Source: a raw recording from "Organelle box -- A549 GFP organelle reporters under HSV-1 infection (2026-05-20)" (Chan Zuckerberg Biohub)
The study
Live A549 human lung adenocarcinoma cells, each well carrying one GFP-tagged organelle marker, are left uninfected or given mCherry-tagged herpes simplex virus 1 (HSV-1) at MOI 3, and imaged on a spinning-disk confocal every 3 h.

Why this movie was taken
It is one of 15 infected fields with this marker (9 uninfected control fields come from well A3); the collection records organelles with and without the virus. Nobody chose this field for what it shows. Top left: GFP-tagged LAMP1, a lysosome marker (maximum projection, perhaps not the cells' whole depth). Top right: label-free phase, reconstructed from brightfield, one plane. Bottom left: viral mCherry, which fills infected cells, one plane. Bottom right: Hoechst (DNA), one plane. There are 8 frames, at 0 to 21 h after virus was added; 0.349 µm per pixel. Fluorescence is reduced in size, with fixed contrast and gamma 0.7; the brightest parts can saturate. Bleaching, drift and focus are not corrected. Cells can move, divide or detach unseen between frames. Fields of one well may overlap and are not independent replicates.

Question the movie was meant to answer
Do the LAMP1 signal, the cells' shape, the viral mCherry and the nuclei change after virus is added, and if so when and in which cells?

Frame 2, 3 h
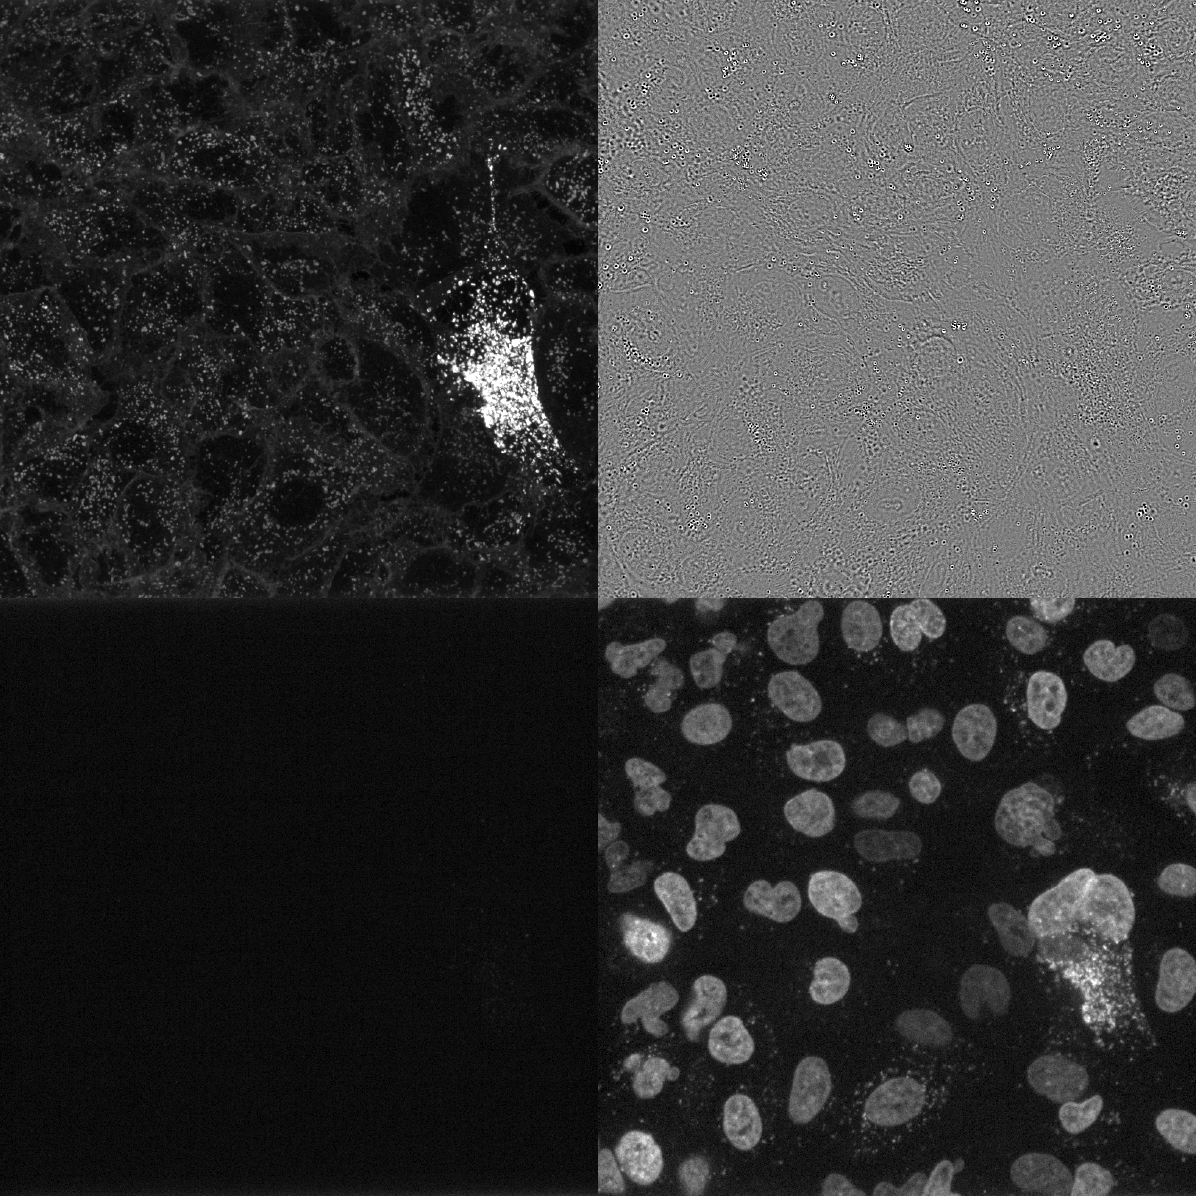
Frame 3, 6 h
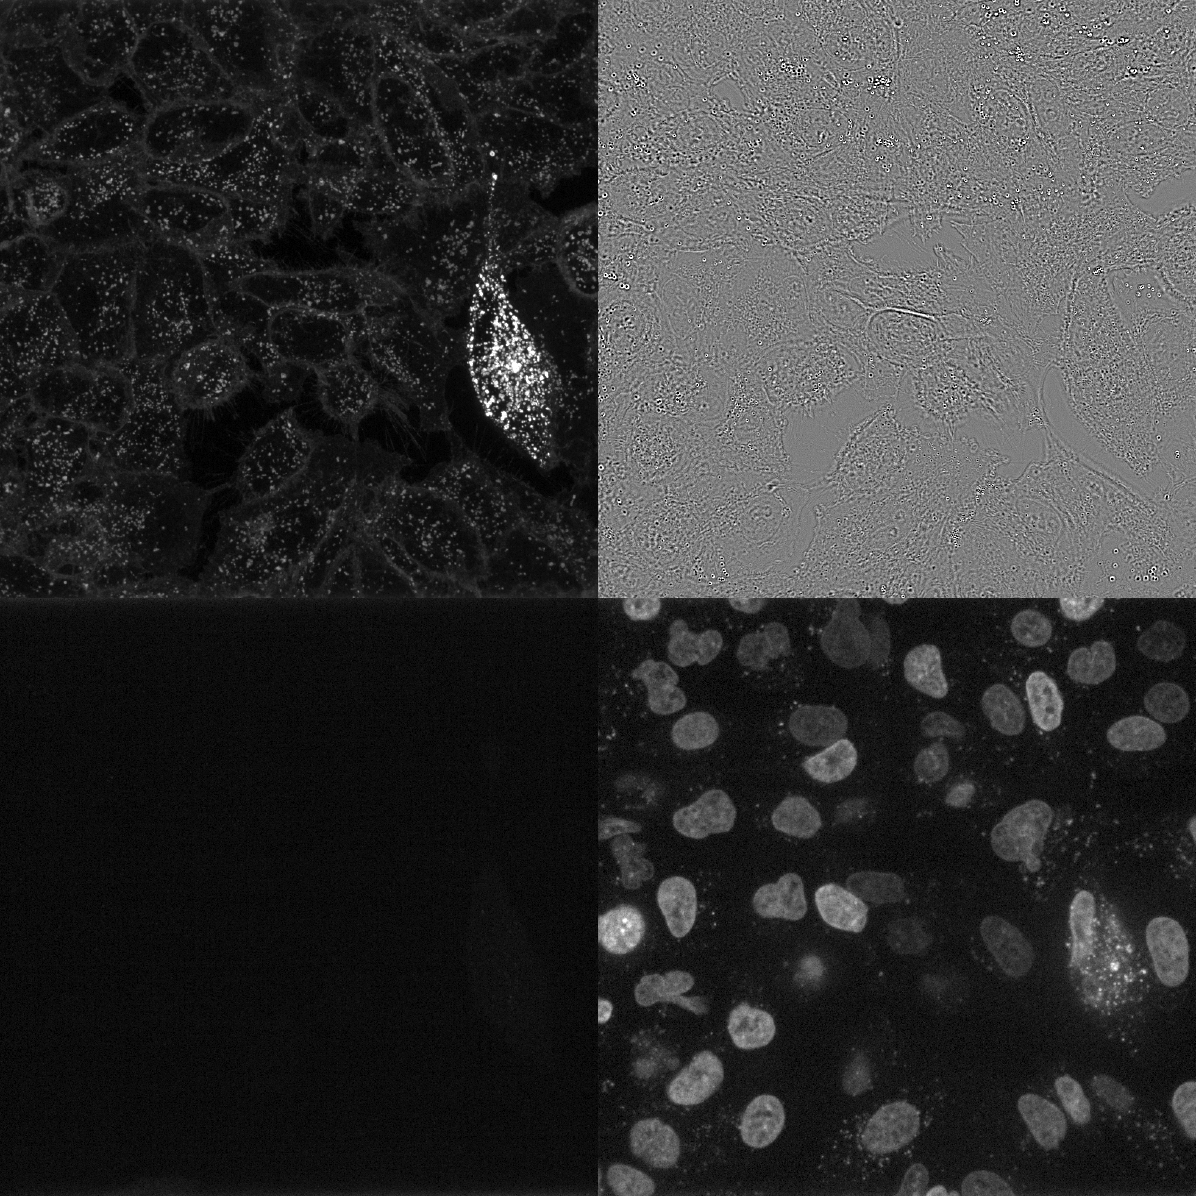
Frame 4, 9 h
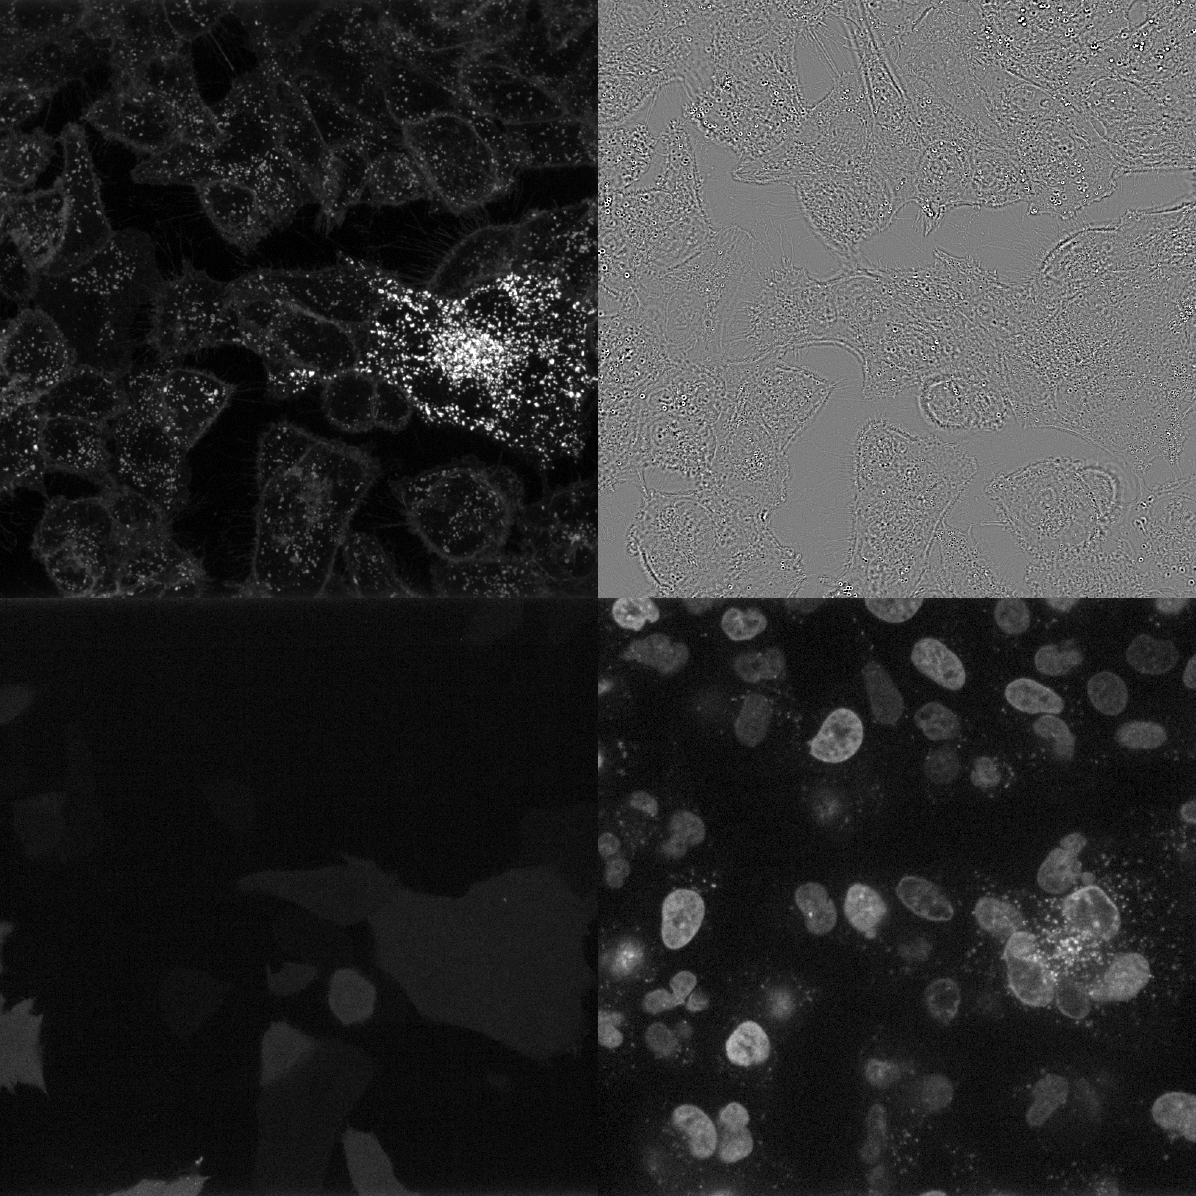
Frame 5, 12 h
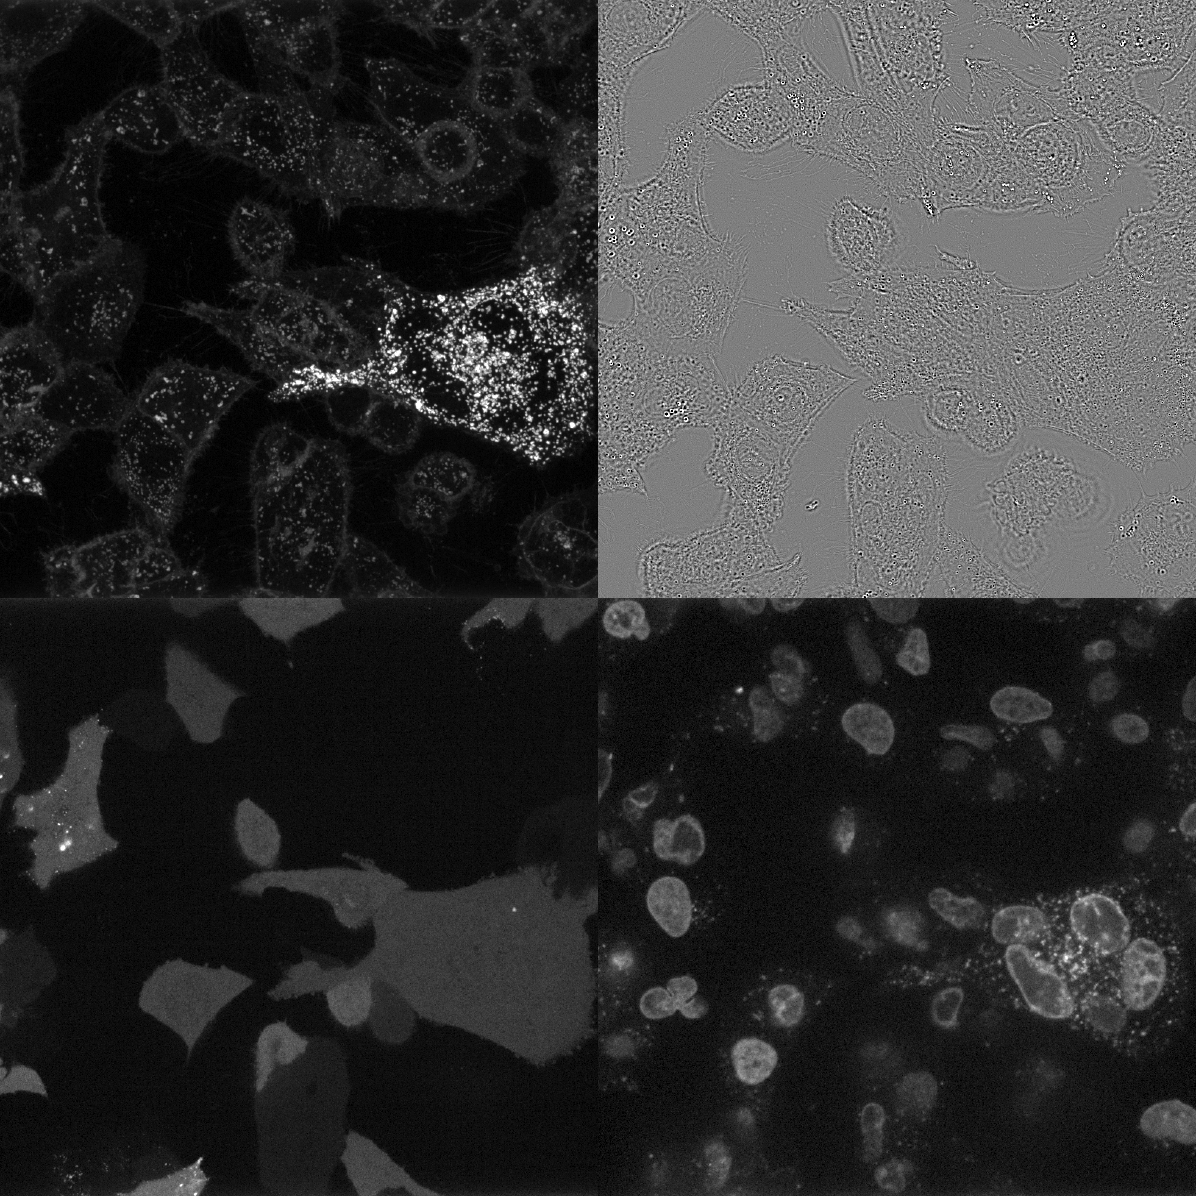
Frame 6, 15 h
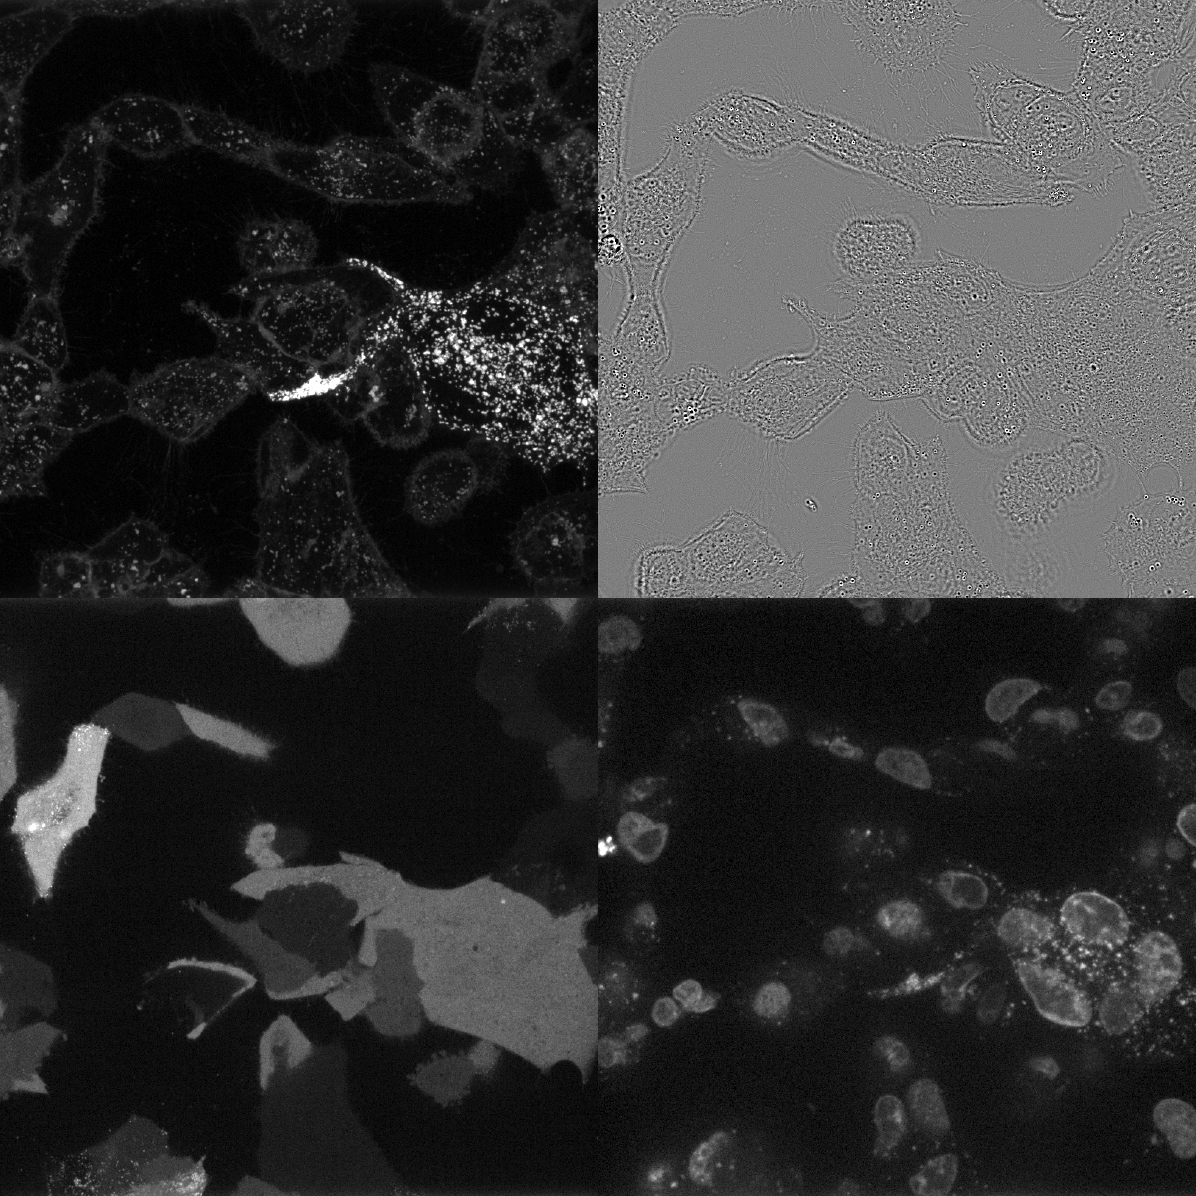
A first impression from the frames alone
The lysosome-rich cell spreads into a multinucleate territory while the surrounding sheet retracts. Seen: this cell is a narrow LAMP1-packed spindle with one clear nucleus at 6 h. By 9 h it is a broad territory with nearly even mCherry, five or six nuclei around a central LAMP1 cluster, and wide gaps opening nearby. Known: HSV-1 glycoproteins can fuse plasma membranes. Inference: the territory could be a virus-induced syncytium, or a pre-existing giant cell that contracted and respread. Clustered nuclei and a large vesicle-filled area at 0 h favour the second, so confidence in fusion is low to moderate. The net spreading runs against the cytopathic retraction elsewhere and is unusual under either history.

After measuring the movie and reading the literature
Giant lysosome-rich cell shrinks, then re-spreads during herpes infection
One rare cell packed with bright lysosomes, which already seemed to hold several nuclei when herpes virus was added, drew in to a narrow spindle by 6 hours and spread out again by 9 hours as neighbouring cells pulled apart; whether it also fused with neighbours could not be settled.

What cannot be settled comes first. Hoechst is one slice, so nuclei cannot be followed through the 6 h spindle, and a haze test for hidden nuclei failed on Hoechst-bright vesicles. Fusion is neither shown nor excluded. Everything below concerns one cell; none of five other movies repeats it.

Seen: at 6 h the lysosome-rich cell is a spindle of about 1,390 µm² with faint viral mCherry. At 9 h an evenly labelled territory of roughly 3,900 µm² replaces it, with five nuclei, while gaps open nearby. All five nuclei carry the territory's mCherry (28.7-31.9); an adjacent nucleus outside reads 1.1-1.6. LAMP1 vesicles avoid three of the five clearly and two weakly or not at all, so overlap of cells is unlikely but not excluded.

The one-nucleus start is misleading. The same LAMP1-bright mass has at least three or four clustered nuclei at 0 h and two large plus one dim at 3 h. Its footprint, referenced to dim vesicles in the same frame to cancel bleaching, falls from at least 3,205 µm² to 1,203 by 6 h and returns to at least 2,694 at 9 h and 3,979 at 12 h; the pattern holds at three thresholds. The 0 h and 9 h values touch the frame edge, so a second lysosome-rich cell leaving or entering is possible. One uninfected giant keeps a similar nuclear cluster for 21 h. I favour a pre-existing giant cell that contracted and re-spread (about 70%). That the virus drove this, or that retraction made room, is untested.

For fusion: the flat right neighbour vanishes as a similar nucleus appears inside the territory, but it lay near the frame edge. The left strip's mCherry goes from 0.66 of the territory's at 9 h to 1.14 and 0.95 at 12 and 15 h, and an arm in B_3_6 behaves alike. Against: bright lysosomes did not enter the strip at 12 h (0.06%, below the field's 0.19%), the ratio overshoots equality, and levels part again by 18-21 h. Other touching cells keep distinct levels.

Artefacts: maximum projection of GFP cannot create the mCherry or phase outline, but it hides depth, so stacked vesicles in the spindle lower its apparent area. Single-plane Hoechst does create the apparent one-to-five jump. Three-hour sampling hides the event itself. No splice was seen.

Nearest opened work is strain-dependent HSV-1 syncytia in Vero cells (PMC10675736) and drug-induced giant A549 cells (PMC6199859). What is left as new is a single case.

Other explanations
1. The giant plus fusion with one or two neighbours at 6-9 h (about 35%; can coexist with the main reading). FOR: the flat right neighbour (nucleus 569,351; 281 µm²; integrated Hoechst 530) is gone at 9 h and a similar nucleus (533,372; 253 µm²; 506) lies inside the territory at its mCherry level, without the rim of the two large nuclei. AGAINST: that neighbour was about 10 µm from the frame edge and could have left; Hoechst per pixel, scaled to a reference nucleus, fits a giant-cell nucleus about as well (values); the left match is poor (141 against 235).
2. De novo syncytium from a one-nucleus cell (about 5%). AGAINST: several nuclei at 0-3 h; neighbours at mCherry background at 6 h.
3. Later fusion with the left strip, 9-12 h (about 35%). FOR: strip/territory mCherry 0.66 at 9 h with a step, 1.14 at 12 h and 0.95 at 15 h without one; bright LAMP1 1.5% of strip pixels at 15 h against 0.05% in the left field. AGAINST: bright LAMP1 was 0.06% in the strip at 12 h, BELOW the left-field 0.19% and below its own 0.4% at 9 h; a ratio of 1.14 overshoots equality; strip/territory is 0.87 at 18 h with a trough in the profile, and separate levels again at 21 h.
4. Overlap of separate cells (about 10%). AGAINST: nuclei carry territory-level mCherry and most are LAMP1-poor. FOR: one large nucleus is not LAMP1-poor at 9 h (0.207 against 0.216 around) and the left one barely is (0.087 against 0.099).
5. A second lysosome-rich cell leaving and re-entering at the right edge (about 10%), from the clipped 0 h and 9 h footprints.
6. Artefact (under 3%), see report.

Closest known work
Nearest opened: PMC10675736 (passages): HSV-1 HB94 makes obvious syncytia with gathered nuclei, HN19 mostly detachment with little fusion. Same: multinucleation and retraction under HSV-1. Different: syncytia were scored in fixed Vero cells at MOI 0.01; no LAMP1, no tracking, no pre-existing giant cell.
PMC6199859 (opened at passages): staurosporine turns A549 cells into flattened polynucleate giants, a significant fraction in treated but not untreated cultures. Same cell line and giant form; drug-induced, uninfected. It does not predict many giants in untreated wells.
PMC10892784 (opened at passages): strain ANG forms syncytia instead of wild-type plaques; the strain used here is unstated.
PMC13556964 (opened at passages): review of syncytium-forming HSV-1.
PMC5378911 and PMC6832731 (not opened; abstracts): HSV-1 marginates chromatin, as in the rimmed nuclei.
Left as new: only that one already multinucleate, lysosome-rich cell spread while the infected sheet around it retracted; a single case.

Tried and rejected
De novo fusion from a one-nucleus cell: disfavoured by nuclei at 0-3 h. Stage jump or splice: not seen. Stacked neighbour: disfavoured but with two weak LAMP1 voids out of five at 9 h. Identifying nuclei by integrated Hoechst: inconclusive. Out-of-plane haze at 6 h: contaminated, inconclusive. Raw LAMP1-bright pixel counts: replaced by bleach-referenced footprints. Strip ratio at 21 h: the reference box had fallen off the territory, so that ratio is discarded. Counting all mCherry contacts: looked at by eye only, not a systematic tally; steps lost in two contacts (main, B_3_6) while several others stay stepped.

